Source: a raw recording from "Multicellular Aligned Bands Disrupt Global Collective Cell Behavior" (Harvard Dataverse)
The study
The authors confine primary pig aortic valve interstitial cells to microcontact-printed circular collagen islands on soft (~20 kPa) polyacrylamide gels and study the cells' collective behaviour.

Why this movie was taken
It is one of several 24 h time-lapses of untreated islands, separate from the daily-imaging and calcium-depletion experiments; it was not selected for any event. Cell type is inferred from the paper. One island, nominally 400 µm across, single view. Grey is phase contrast; red is the authors' overlay, inferred to be propidium iodide (dead-cell nuclei), reportedly applied at the start. Red brightness is uncalibrated and changes across the whole experiment, so fading does not mean recovery or clearance. 50 frames; 30 min per frame (about 24.5 h) and about 1 µm per pixel are inferred, with no printed clock or scale bar. Culture age at the start is unknown; no stimulus is recorded. The crop follows the island; any black margins lie outside the camera field. Abrupt whole-frame focus or shading changes are artefacts. Grey was divided by each frame's median and shown at fixed contrast.

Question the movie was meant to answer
How, if at all, do the shape, orientation, arrangement and movement of cells in a confined island change over about a day, and where and when does red label appear?

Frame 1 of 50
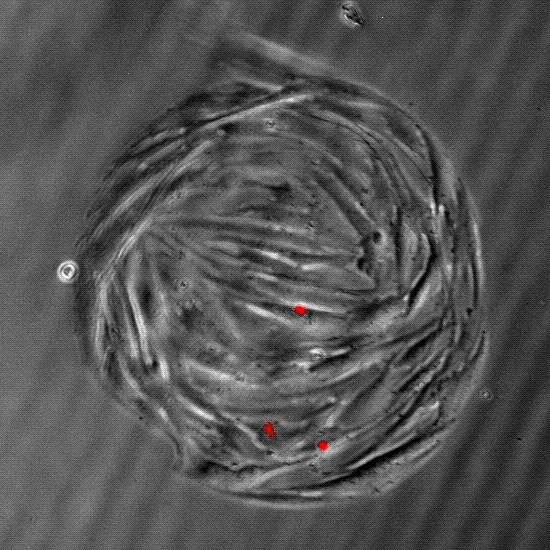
Valve interstitial cells are the fibroblast-like cells that maintain the collagen-rich matrix of the aortic valve leaflet. They spread through integrin adhesions, pull with actomyosin, and in culture often become contractile myofibroblasts. Here collagen is printed only as a disc on soft gel, so cells cannot adhere beyond its edge. In other confined spindle-cell layers, cells line up with the boundary and with their neighbours. A disc cannot satisfy both everywhere, so orientation defects must remain inside. The movie asks whether this arrangement is stable, flows or reorganises over a day, and where cells die.

The island is already crowded and strongly ordered, so we join well after attachment and spreading. Long, slender cells wrap the rim in overlapping, nearly circumferential bundles, whereas a parallel group cuts across the middle and meets the curved cells on one flank at a disordered, dark-pitted junction, probably near an orientation defect. Individual borders are hard to trace, and cells may be stacked. Alignment suggests shared tension, but phase contrast does not measure force, and one frame cannot show movement. Three compact spots of presumed propidium iodide, one among the central cells and two toward the lower rim, suggest a few membrane-compromised cells within an otherwise intact-looking layer.

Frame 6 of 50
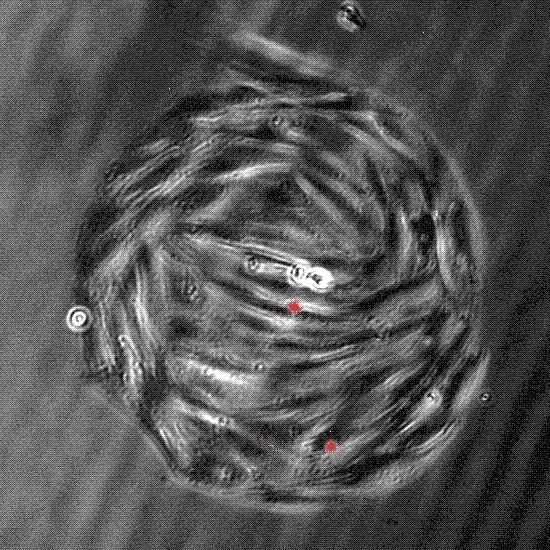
The island keeps its basic pattern over about 2.5 h while cells slide along it, so confinement and neighbour alignment seem to hold cell orientation even as individual cells move. Cells in the outer ring creep counter-clockwise around the disc at roughly 2-3 µm per hour. The central band still runs between two flanking junctions where it meets curved rim cells, which fits the two +1/2 defects found in other spindle-cell layers confined to discs (PMC8767198). The junction toward the rim where the band fans out persists. At the opposite one, the small dark pits blur into a single dark patch, partly because focus softens. Over the last hour a jagged gap about 20 µm wide opens between two steep cells next to it, probably because neighbours pull apart where their directions disagree.

A chain of rounded, refractile bodies appears abruptly along the central band in the latest frame. It could be a cell rounding up to divide, a cell detaching, or material settling from above. It carries no visible label, which does not exclude early death. Two original labelled nuclei stay nearly in place; the third fades to a trace and shifts about 15 µm toward the rim, and no new one appears.

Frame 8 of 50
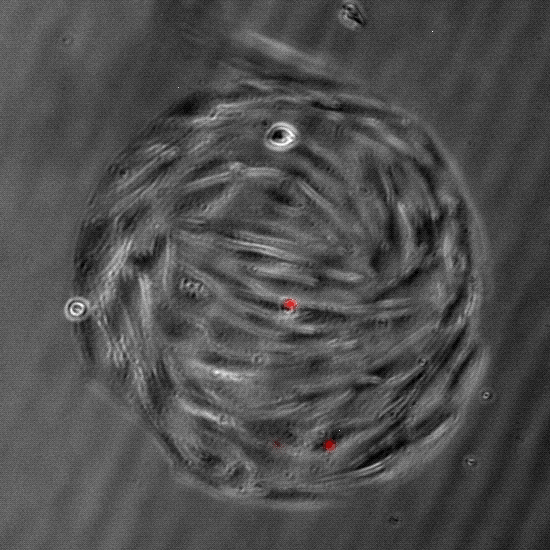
Individual cells probably round up and respread while the aligned layer around them holds its pattern. The refractile bodies on the central band are gone one frame (30 min) later. Elongated cells lie along the same axis there, with no hole and no label. That weakens death in place and would fit a cell dividing along the band and its daughters flattening, but two daughters cannot be traced, and loose material washing away would look the same.

A single bright, rounded cell now appears among the curved cells near the upper rim, where none stood out 30 min before. Mitotic entry is a good candidate, since animal cells loosen adhesions and stiffen their cortex to round up, but a floating or detaching cell remains possible until we see what it leaves.

At one end of the band, a jagged dark patch opens beside the steeper rim cells, perhaps a small gap where neighbours pull apart at the orientation mismatch. The two strong labelled nuclei stay put, and no new one appears.

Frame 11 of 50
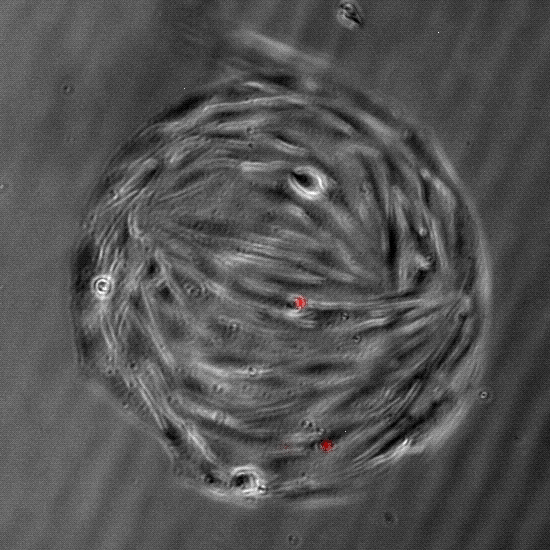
Cells in this crowded layer are still dividing, and their neighbours absorb each division without losing alignment. The rounded cell near the upper rim becomes two touching round bodies side by side 30 min later, and these flatten over the next hour among elongated neighbours. This strongly supports mitosis over detachment. The pair lies roughly along the local cell axis; in other elongated cells, interphase shape and adhesions often orient the spindle, but one pair cannot show a rule here.

At the jagged patch by the band's end, a bright, elongated body appears within 30 min, then flattens into slender cells flanking dark pits. It is probably a second division, so the patch may have been a cell retracting before rounding rather than neighbours pulling apart. Two more rounded cells now appear, one inward of the first division and one at the lower rim; their fate is open.

The opposite end of the band narrows toward the rim, sharpening that orientation mismatch, while no new propidium iodide appears.

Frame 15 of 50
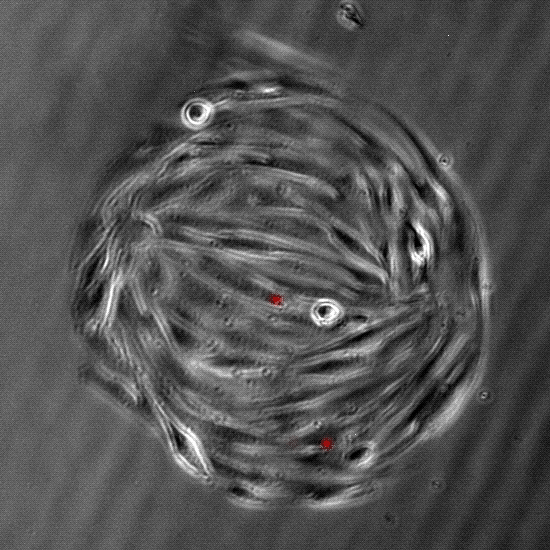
Valve cells across the island keep dividing, and their daughters settle along whatever direction the local layer already follows. The two rounded cells left open earlier each become a touching pair within 30 min, confirming them as divisions, and both pairs flatten over the next 30-60 min. A third cell, among the steep cells beside the band's narrowing end, rounds into a lemon shape with thin tails, then becomes two bodies stacked along that steep axis, which flatten again within 30 min. A fourth, inside the upper-left flank, rounds up, then becomes a knobbly chain along its neighbours and flattens, probably another division. Matches to several different local axes strengthen the idea that elongated neighbours or retained adhesions orient division, although the sample is small.

New rounded cells stand out on the central band and upper rim, and a refractile lens appears beside the steep cells; their fates are unresolved. Beside the band cell, the central labelled nucleus jumps about 25 µm along the band, away from the converging end, within one frame, while the lower one stays put. Rearranging neighbours probably carry this dead remnant passively. No new propidium iodide appears, and the curved rim-and-band arrangement persists.

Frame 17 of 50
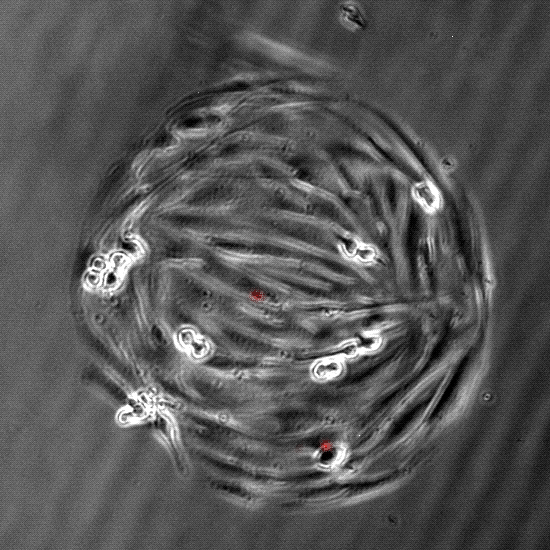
Division in the island has sharply accelerated, with more cells rounding up in this hour than in any earlier interval. The upper-rim cell left open becomes a pair within 30 min, then flattens. The lens beside the steep cells becomes a beaded, two-lobed body along their axis and then thin strands, probably another division. Teardrop cells inside the left flank and in the converging band meanwhile round into touching pairs, mostly along local cell axes. Two adjacent left-rim cells become a four-body cluster, probably two simultaneous divisions, though its axes cannot be assigned. This may be a partly synchronised cohort, perhaps from culture handling, or chance clustering. A further rounded cell appears at the upper-right rim.

The central rounded cell flattens without a visible pair, so its division remains unproven. At the lower-left rim, a spindle-shaped cell becomes a lobed column, then a knotted, refractile mass with a tail. Division followed by blebbing is possible, but so is detachment or death; it carries no label.

The central labelled nucleus drifts further along the band, away from the converging end. A newly rounded cell abuts the stationary lower one, but no new label appears, and the surrounding alignment persists.

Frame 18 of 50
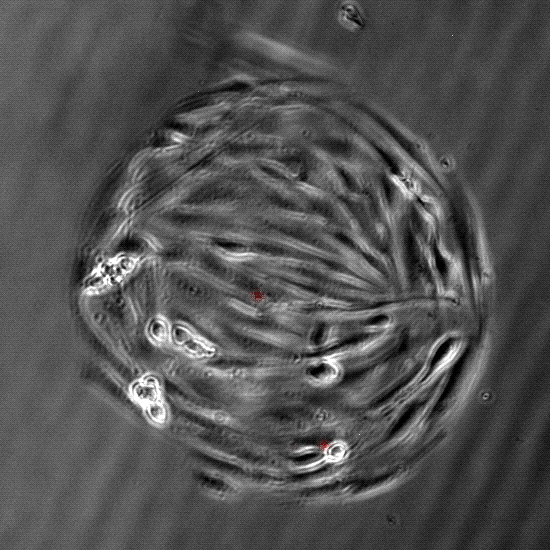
The burst of division is now passing into respreading, as daughters rebuild adhesions within 30 min and rejoin the existing alignment. Both refractile groups in the converging band lose their paired outlines: the upper pair has flattened out of sight, and the lower leaves one teardrop cell beside a small dark gap. The left-rim cluster flattens into a knobbly patch, which fits the surface blebbing common as cells exit mitosis, and the rounded cell on the upper-right rim gives way to a bumpy strip along the edge.

Rounding has not stopped. A round cell now sits beside the two-lobed left-flank pair, and a thickened teardrop appears at the lower-right rim, perhaps rounding up. Beside the lower labelled nucleus, the rounded cell becomes a round body and an elongated one, probably unequally spread daughters.

The lower-left mass loses its tail and compacts into several lobes. Shed adhesion is likely, but detachment, death and division all remain possible. Neither labelled nucleus shifts appreciably, and no new label appears.

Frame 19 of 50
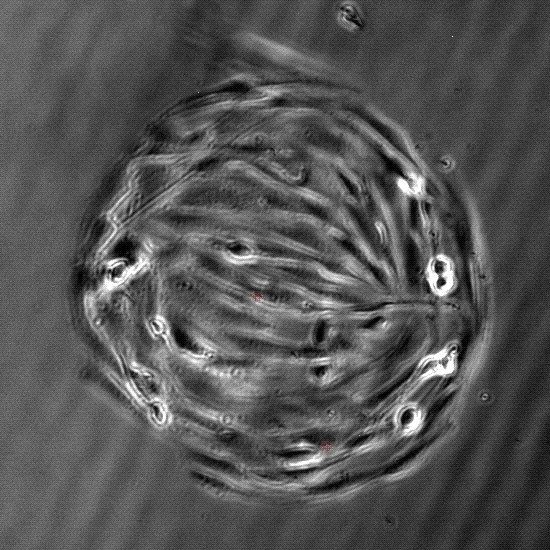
Cells continue to enter division while the previous cohort respreads, so the burst is staggered rather than strictly synchronous. Among the steep cells beside the band's narrowing end, a sharp figure-eight pair appears where no rounded cell stood 30 min ago. Rounding and cleavage probably both fell within this interval, with the pair again along the steep local axis. The lower-right teardrop shortens into a knobbly body still tethered by its tail, perhaps a blebbing division, and a nearby cell rounds up.

Beside the lower labelled nucleus, the round body is replaced by slender profiles on either side along the rim, consistent with daughters spreading apart. The left-flank bodies and the converging-band teardrop also flatten. The lower-left mass largely opens into a flatter patch, leaving one small round body; that favours respreading, perhaps after division, over the wholesale detachment or death considered earlier.

The labelled nuclei dim but stay put, which says nothing about recovery; no new label appears.

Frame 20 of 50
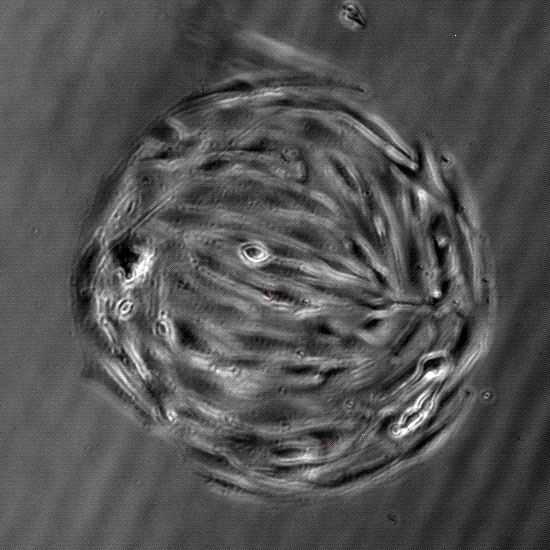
Respreading now outpaces rounding, and the figure-eight pair among the steep cells shows how daughters rejoin the layer. Within 30 min, two small refractile knobs, well apart along the same steep axis beside dark pits, replace the touching bodies. They are probably daughters that flattened and crawled apart along the local alignment.

At the lower right, the tethered body opens into a flatter, hollow-looking cell, while the nearby round cell elongates into a lobed body along the rim, plausibly dividing. The remnant at the lower-left rim flattens further, supporting respreading. At the left flank, the bright rounded cell is gone, leaving a ragged dark gap, and a small round body about half its width now lies nearby. Unequal respreading after division, a shed fragment, retraction and detachment are all possible.

A dark-centred cell on the central band becomes a compact lemon shape, perhaps entering mitosis. It and the labelled nucleus both shift toward the converging end by a similar distance, about 15 µm, while the lower labelled nucleus barely moves. This strengthens the case for passive carriage by locally moving neighbours. No new label appears.

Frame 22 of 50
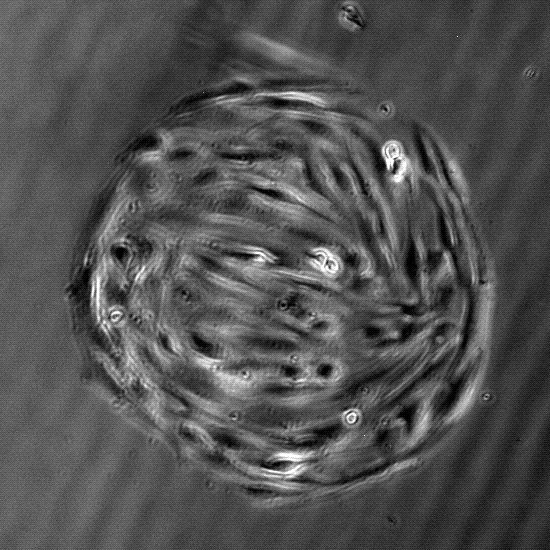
Division continues across the island, and the central lemon-shaped cell now looks like a true mitosis. Within 30 min it becomes two unequal bodies along the band, then at least one slender, refractile profile by the current frame, consistent with daughters respreading. Further along the same band, a round cell appears and then forms a touching, slightly oblique pair 30 min later.

At the upper-right rim, a long cell lying along the edge is replaced by a round body with a thin tail, probably a retained attachment, which then becomes a stacked pair. That pair lies closer to the adjacent steep cells than to the tail, so retained adhesions alone may not set the final axis; the bodies could also have rotated after cleavage.

The lower-right cells flatten within 30 min, and the left-flank gap narrows, probably as cells respread into it. A small round body near the lower rim is unexplained. Neither labelled nucleus is visible any longer, which cannot be read as clearance, and no new label appears. The converging band end persists.

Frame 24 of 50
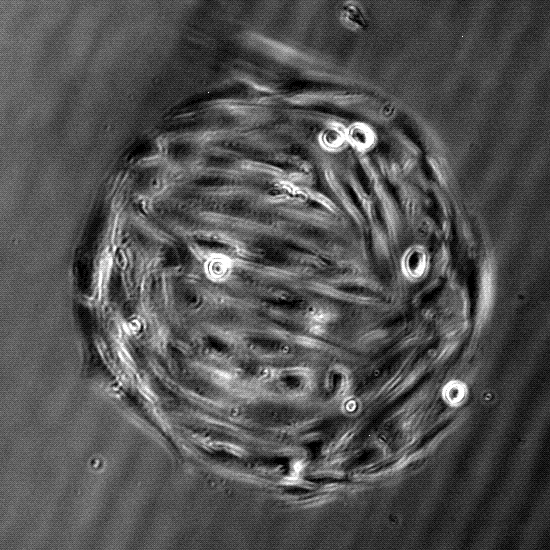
Division surges again: several cells round up within 30 min just as the previous daughters respread, so the earlier acceleration was not one isolated burst. By the current frame, rounded cells sit on the central band, among the steep cells and at the lower-right rim; the first still has a thin tail, probably a retained attachment. Two touching bodies near the upper rim are each about as large as a single rounded cell, so they may be two neighbours in mitosis rather than sister daughters.

At the lower rim, a lens-shaped cell lying along the edge becomes a pair stacked across it, then mostly flattens beside a dark gap. This is a clearer exception to division along the local axis, although rotation after cleavage remains possible. An upper-band cell rounds, then becomes a knobbly chain along the band, consistent with division and respreading.

The small round body near the lower rim drifts inward without cleaving, making mitosis less likely. No new label appears, and the band still converges.

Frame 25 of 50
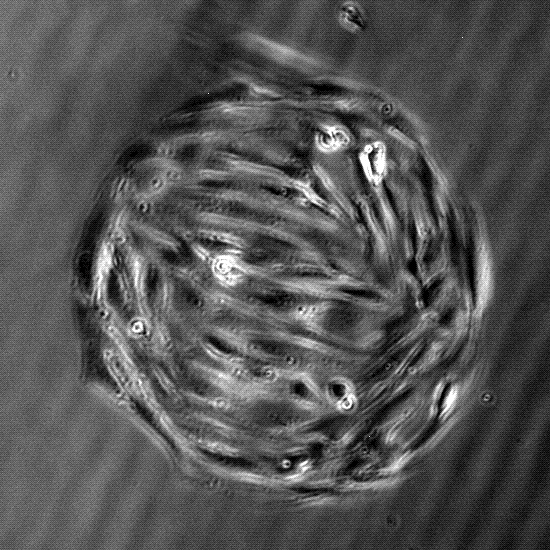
The cohort that rounded up 30 min ago is already leaving mitosis and respreading, which fits a rapid cleavage-and-adhesion cycle. The two touching bodies near the upper rim take separate courses. One becomes two overlapping lobes in place, while the other shifts toward the steep cells and stretches along their axis into a hollow wedge with a small bleb. That favours two neighbouring mitoses over sister daughters, although only the first now looks divided.

The rounded cell among the steep cells is replaced by slender, kinked profiles beside dark gaps, consistent with daughters separating along that axis, though no cleavage was caught. The lower-right cell flattens into a lens along the rim; division is unproven there too. The central cell keeps its round body but gains a knobbly lobe on one side, perhaps an unequally spread daughter or blebbing, with band-aligned processes still attached.

Dark, lens-shaped patches stand out among left-flank cells, but the soft focus cannot tell gaps from flattened cell bodies. No new label appears, and the converging band persists.

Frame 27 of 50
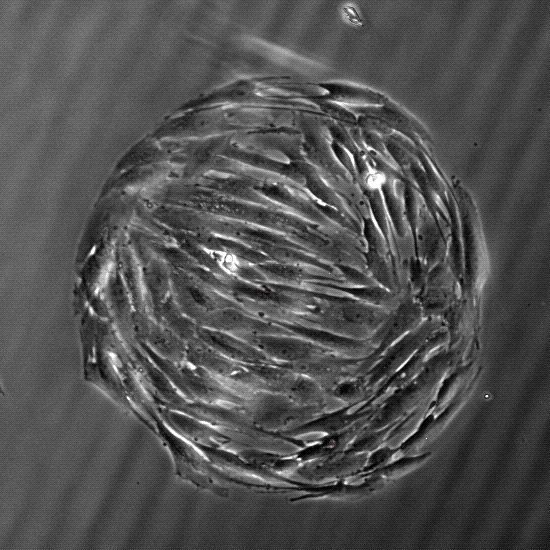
The island is still respreading daughters into its aligned layer, but the two remaining refractile cells are slower than most. The divided pair near the upper rim flattens within 30 min, leaving slender cells along the steep local axis an hour on. The neighbouring wedge becomes a bright body with a second lobe, then a notched, compact one, so its division remains unproven. The central cell breaks into a knobbly cluster, then a round body with a band-aligned process. Prolonged blebbing after mitosis would fit, but so would a failing cell; it carries no visible label.

Faint propidium iodide is visible again in the central band and lower rim within 30 min, as focus sharpens. Both sites lie close to where the label was last seen, so these are probably the original remnants and their disappearance was not clearance. The central one then shifts 10-20 µm away from the converging end.

With sharper focus, flattened cells are seen to fill much of the left flank. The band still converges on the same mismatch, which therefore survives these divisions.

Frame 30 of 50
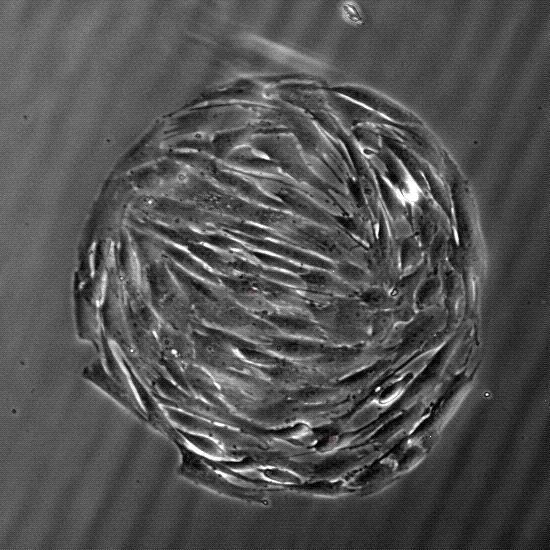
Valve cells keep cycling through rounding, division and respreading. Near the lower rim, a lens-shaped cell lifts its edges, becomes a touching pair along the rim within 30 min, then flattens to one small teardrop body 30 min later. Another hollow lens at the lower right may be starting the same sequence. The central cell opens into a flattened, hollow profile and rejoins the band without label, so respreading now looks likelier than failure. The refractile cell near the steep cells stays round, drifts toward the rim, then stretches along their axis without visible cleavage; delayed mitosis or loosened adhesion could explain it.

Beside the converging end, cells become broader and polygonal, and the sharp band tip blunts. Conflicting neighbour alignments probably deprive them of one elongation axis, so the mismatch is remodelling even though it persists.

The central labelled nucleus drifts about 10 µm further from the converging end, having moved toward it hours earlier, so carriage inside the band is local and reversible. The outer cells behave differently and keep creeping counter-clockwise at roughly 2-3 µm per hour, so the island is not without net flow. No new label appears.

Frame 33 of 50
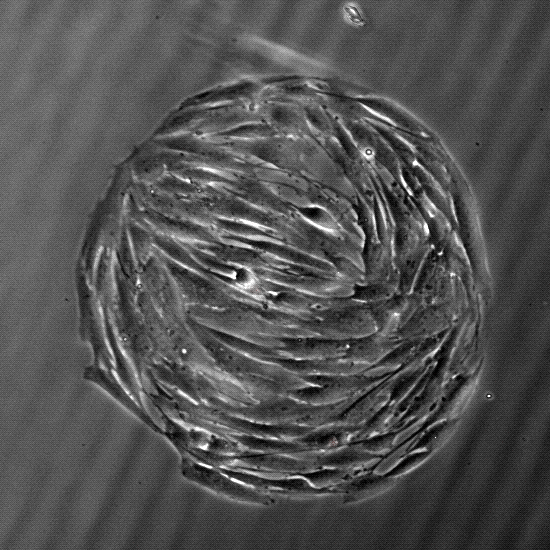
Valve cells keep dividing, and their daughters still settle along the local axis. At the lower-left rim, a lens-shaped cell becomes a two-lobed refractile body within 30 min and two clear, touching daughters along the rim by an hour, then flattens to a few refractile knobs. The lower-right lens rounds into a bean-shaped body turned across its neighbours, then gives way to slender rim-aligned cells 30 min later. Division is likely, though cleavage was not caught. The refractile cell near the steep cells also flattens among them, favouring respreading over detachment.

On the band, two dark-centred cells thicken at their middles while keeping tapered tails, perhaps retracting before mitosis.

At the mismatch, band cells now end in broad, blunt fronts against the steep cells, forming a sharp, jagged seam. The blunting I noted earlier was therefore probably local remodelling, not the mismatch dissolving.

The central labelled nucleus stops its drift, while the lower one stays put. No new label appears.

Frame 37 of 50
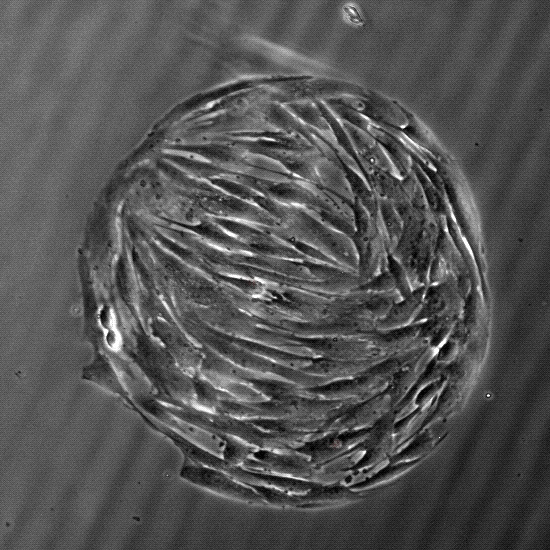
The mismatch at the band's converging end keeps its place while the cells forming it change shape. The blunt fronts taper back to a point within 30 min, so the jagged seam was a passing arrangement. Beyond that point, slender steep cells give way to broad, angular ones whose edges shift from frame to frame, while cells along the nearby rim remain long and aligned. Competing neighbour directions probably favour polygonal spreading there, though local crowding could contribute.

Divisions continue. At the left rim, a cell rounds into a teardrop with a thin tail, then becomes a touching pair along the rim 30 min later. Of the two thickened band cells, the upper gives way to slender, crossing profiles and the central one to small knobs within 30 min; both then flatten. Division is plausible, but no cleavage was caught. Beside the lower labelled nucleus, a dark-centred cell briefly thickens and respreads. New refractile, lens-shaped cells at the lower-right rim remain unresolved. A knobbly group on the band abuts the central labelled nucleus, so it may be debris of that dead cell rather than a division.

The lower labelled nucleus stays put; no new label appears.

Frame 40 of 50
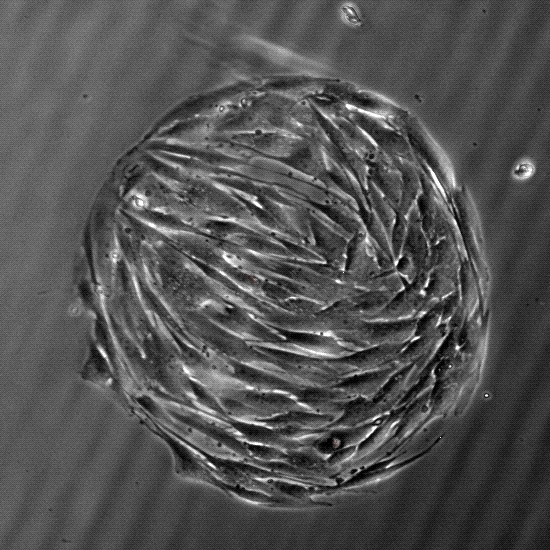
Respreading now dominates over rounding: for about 1.5 h no touching pair is caught, although a fast division could fall between frames. The left-rim daughters lose their refractile outlines within 30 min and rejoin the circumferential cells. The lower-right lenses and the knobbly band group also flatten over 30-60 min; none shows cleavage, so their division remains unproven.

The mismatch keeps changing its cell contacts. Band cells first reach the steep cells at a sharp point, but their visible tips then lie further back, and short, angular cells occupy the space between. Several steep cells now converge on a common point beside a dark, rounded profile. Retraction and neighbour exchange probably broaden the junction without resolving its competing directions.

A round, refractile body appears inside the left flank after an hour and persists; early mitosis, blebbing or loose material are possible. Both faint labelled nuclei stay nearly in place, and no new label appears.

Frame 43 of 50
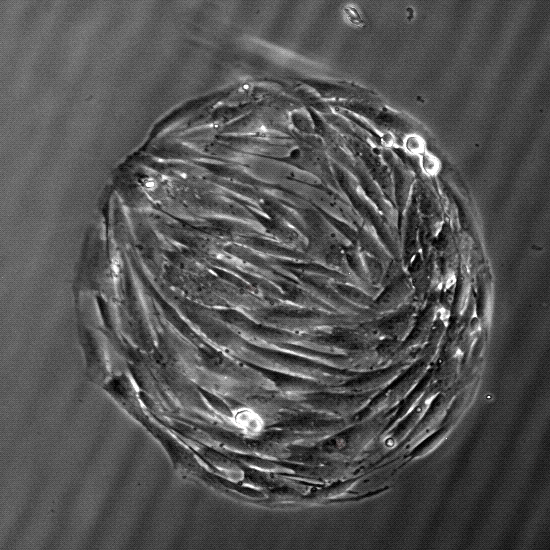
Division resumes after the lull, and again the cells mostly divide along the local layer. At the upper-right rim, a refractile body appears within 30 min and is a large teardrop with a rim-aligned tail 30 min later. It then becomes a touching pair along the edge, so retained attachments may have helped orient this division. The smaller round body beside the pair is unresolved. Near the lower rim, a lens-shaped cell rounds up, then becomes two closely apposed bodies along its neighbours' direction, probably daughters. Another refractile cell lower on the band comes and goes without visible cleavage.

At the mismatch, steep and band cells now meet at a sharp corner. Dark pits and refractile knobs line its outer side, suggesting local retraction or respreading rather than a resolved defect.

The left-flank body drifts and shrinks over 1.5 h without cleaving, so early mitosis looks less likely than loose material or a failing cell. Both faint labelled nuclei stay nearly in place; no new label appears.

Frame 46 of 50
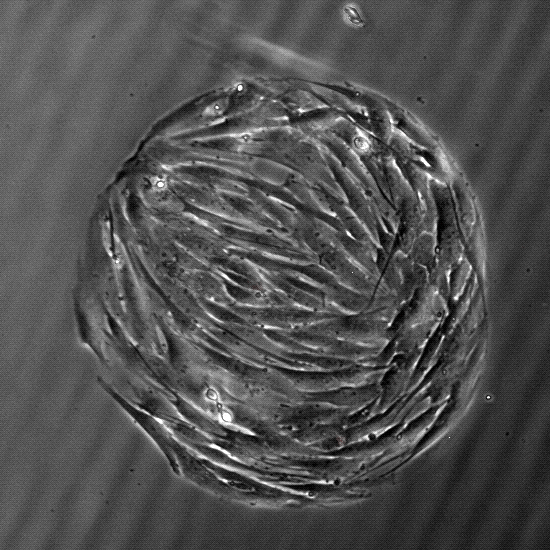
Daughters of the last divisions respread quickly, while cells at the mismatch are drawn out across it. The upper-right rim pair flattens into rim-aligned cells within 30 min. The smaller round body beside it slides nearly 30 µm along the rim in that half hour, in the same counter-clockwise sense as the outer cells, then drifts about 10 µm inward over the next hour without cleaving; loosened adhesion, delayed mitosis or loose material remain possible. Near the lower rim, the two apposed bodies also flatten within 30 min. A teardrop slightly further inward then rounds up and becomes two bodies joined by a thin, beaded link along the local axis, probably a neighbouring division with a lingering bridge, though daughters re-rounding cannot be excluded.

At the mismatch, a dark wedge across the band tips narrows into a long, thin strand, probably a stretched cell or a retracting tail pulled between the two groups. Broad polygonal cells replace the refractile knobs on its outer side, favouring respreading there.

The lower-left rim recedes locally, leaving a small notch, perhaps through edge retraction. The faint labelled nuclei barely move; no new label appears.

